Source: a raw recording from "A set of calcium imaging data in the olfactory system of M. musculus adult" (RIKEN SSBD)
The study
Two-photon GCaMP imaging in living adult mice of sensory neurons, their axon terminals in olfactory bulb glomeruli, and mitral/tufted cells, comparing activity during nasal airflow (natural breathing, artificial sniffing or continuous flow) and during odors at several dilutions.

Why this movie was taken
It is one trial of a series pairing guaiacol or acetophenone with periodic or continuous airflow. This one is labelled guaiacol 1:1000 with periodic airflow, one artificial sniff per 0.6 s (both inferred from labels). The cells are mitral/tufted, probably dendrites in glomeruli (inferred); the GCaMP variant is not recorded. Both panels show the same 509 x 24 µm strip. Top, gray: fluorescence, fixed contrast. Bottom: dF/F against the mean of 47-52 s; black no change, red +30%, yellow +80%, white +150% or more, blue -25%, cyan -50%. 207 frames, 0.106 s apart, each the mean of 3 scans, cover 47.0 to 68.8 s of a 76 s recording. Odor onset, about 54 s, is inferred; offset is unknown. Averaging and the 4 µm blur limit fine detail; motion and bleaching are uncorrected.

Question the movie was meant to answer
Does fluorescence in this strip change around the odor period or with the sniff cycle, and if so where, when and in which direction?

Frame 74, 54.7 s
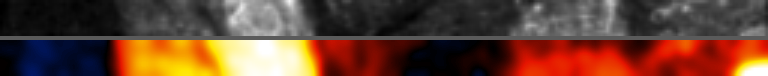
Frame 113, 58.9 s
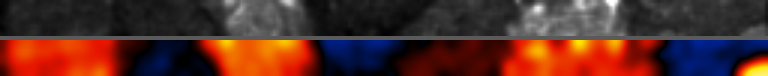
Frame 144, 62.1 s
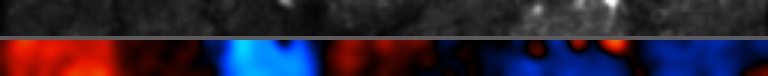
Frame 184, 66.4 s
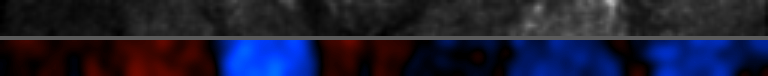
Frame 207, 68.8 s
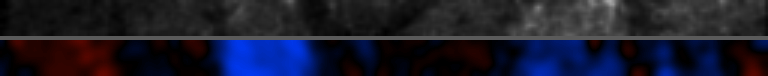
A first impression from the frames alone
Calcium drops below baseline after odor only where excitation was strong, with sharp glomerular edges. Seen: between 60.7 and 61.3 s the strong responders pass from well above to well below their means. The moderately bright glomerulus stays about 40% down for seconds and is still clearly low at 68.8 s, while tissue touching both of its edges sits near baseline. The far end is also lowered although its late odor response was weak. Inference: an after-effect confined to glomeruli points to reduced transmitter release from one receptor type's axons, or to inhibition within the glomerulus, more than to bleaching or drift. If tonic airflow drive sets the baseline, loss of that drive could produce the below-baseline level.

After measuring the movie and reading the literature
One glomerulus drops below rest after odor
After a roughly six-second odor stops, one input unit of the mouse olfactory bulb dropped well below its resting calcium level for at least several seconds in all six trials from one field, while about half of the other strongly excited region-trials did not.

Three tests are missing: a no-odor trial, a signal from the sensory axons, and the source paper. The cause is therefore open. The rule that calcium drops only where excitation was strong came out against the first reader: 10 of 19 strongly excited ROI-trials drop and 9 do not, while the weakly excited far end G drops in 6 of 6 (counted). Without glomerulus C, odor response and later minimum are uncorrelated (-0.03).

What is seen is narrower and firm. In 6 of 6 trials from one field, with guaiacol or acetophenone and periodic or continuous air, the moderately bright glomerulus C falls below its pre-odor range after odor. In the main movie it is at -64% at 61.5-64.5 s and still -51% at the end. The drop ends within 10-13 um at its edges. In 4 of 4 periodic trials its sniff amplitude falls to 0.08-0.24 of before. The trace is in the gray fluorescence, so the colour scale did not create it, although offset handling changes its size. Averaging three scans cannot create a drop lasting seconds.

Airflow had not stopped: brightest glomerulus F keeps 0.90-0.98 of its sniff amplitude in both periodic acetophenone trials. Bleaching does not fit, since C rises again between windows in 5 of 6 trials. Lateral drift is 0-2 px. Axial motion is untested and might contribute to F, which keeps declining.

Loss of ongoing drive to C is my preferred account, about 45% for adapted or refractory sensory axons against 30% for local inhibition or afterhyperpolarization. In guaiacol, C ends at a similar level under both airflow modes from different baselines, and F drops in 2 of 2 periodic but 0 of 1 continuous trials. This agrees with airflow setting the baseline. Against it, floors are less alike after allowing for the dimmer continuous trial, may be the indicator's own minimum, and are higher in acetophenone. Region B, strongly excited by acetophenone, never drops (0 of 3). G is already suppressed during acetophenone and probably reflects another process.

The nearest paper opened, PMC8059884, links below-baseline mitral/tufted calcium to reduced glutamate input, but measures only until 0.5 s after odor. PMC4585128 attributes odor habituation to the periphery. What may be new is the seconds-long loss of airflow modulation after odor in one glomerulus, unless Iwata et al. 2017 already shows it. Axon and tuft imaging with clean-air trials would decide.

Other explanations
(1) Inhibition inside the glomerulus or mitral/tufted afterhyperpolarization: about 30%. For: tuft-confined, seconds long, below the sniff trough. Not separable here from input loss. (2) Lateral inhibition or receptor-level suppression: about 10% for C, but the best reading for G, which in the 2 acetophenone periodic trials is already about -20% in late odor and stays near -30%. (3) Airflow stopped at offset: under 5%; F and B stay modulated. Airflow traces were not available. (4) Bleaching: under 3%; C rises from the post to the end window in 5 of 6 trials, B never crosses threshold in 6 trials. (5) Focus or drift: about 5%; lateral shift 0-2 px. Axial shift was not measurable and could add to the slow deepening of F. (6) Display scaling: excluded as the sole cause, since the drop is in gray fluorescence, though it changes the size. (7) Indicator floor or nonlinearity: could exaggerate loss of sniff amplitude, not the drop itself; untested.

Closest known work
Nearest opened: PMC8059884 (passages): glutamate and calcium imaging of mitral/tufted tufts. Same: below-baseline MT calcium usually with below-baseline glutamate input, OSN adaptation offered as one cause. Differs: its suppression window ends 0.5 s after odor offset. Left as new, if not in the source paper: a seconds-long drop after strong excitation in one glomerulus, with loss of airflow modulation, in 6 of 6 (drop) and 4 of 4 (modulation) trials.
PMC4585128 (passages): 30 s odor reduces later glomerular odor responses for minutes, attributed to OSN adaptation. Differs: tests odor responses, not resting or airflow activity.
PMC13116878 (passages): resting glomerular calcium depends partly on airflow and OSN spiking. Differs: no post-odor undershoot in passages read.
PMC8578712 (passages): MT suppression during odor persists under GABA-B block.
PMC7378796 (passages): sniff-locked MT activity.
PMC6597857 (passages): inhalation-linked suppression seen only when ongoing activity is high.
PMC8092659 (passages): in NCKX4-deficient mice, slow response termination keeps OSNs depolarized and delays renewed firing; relevant only as a possible mechanism.
PMC8474650, PMC3610170, PMC8275716: no matching dip in passages returned; PMC4219419: no match for the words searched. Patterson 2013, PMC3761593: not in the open collection.

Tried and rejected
Bleaching, lateral drift, stopped airflow, saturation, repeated frames and display scaling were checked and rejected as causes for C. 'Drop scales with odor excitation' was tested on 42 ROI-trials and fails without C. The C floor printed for trial 6 in a check (0.086) is a coding slip that reports region G; it is not used, and C's level there is 0.057. Two searches were refused at the search limit, so the literature check is incomplete. Averaging (3 scans per frame), 4 um blur and the 47-52 s reference cannot create a seconds-long drop in gray fluorescence; blur limits edge sharpness in the colour panel, and the excerpt ends at 68.8 s, so full recovery is unseen. One optical plane leaves axial motion open.

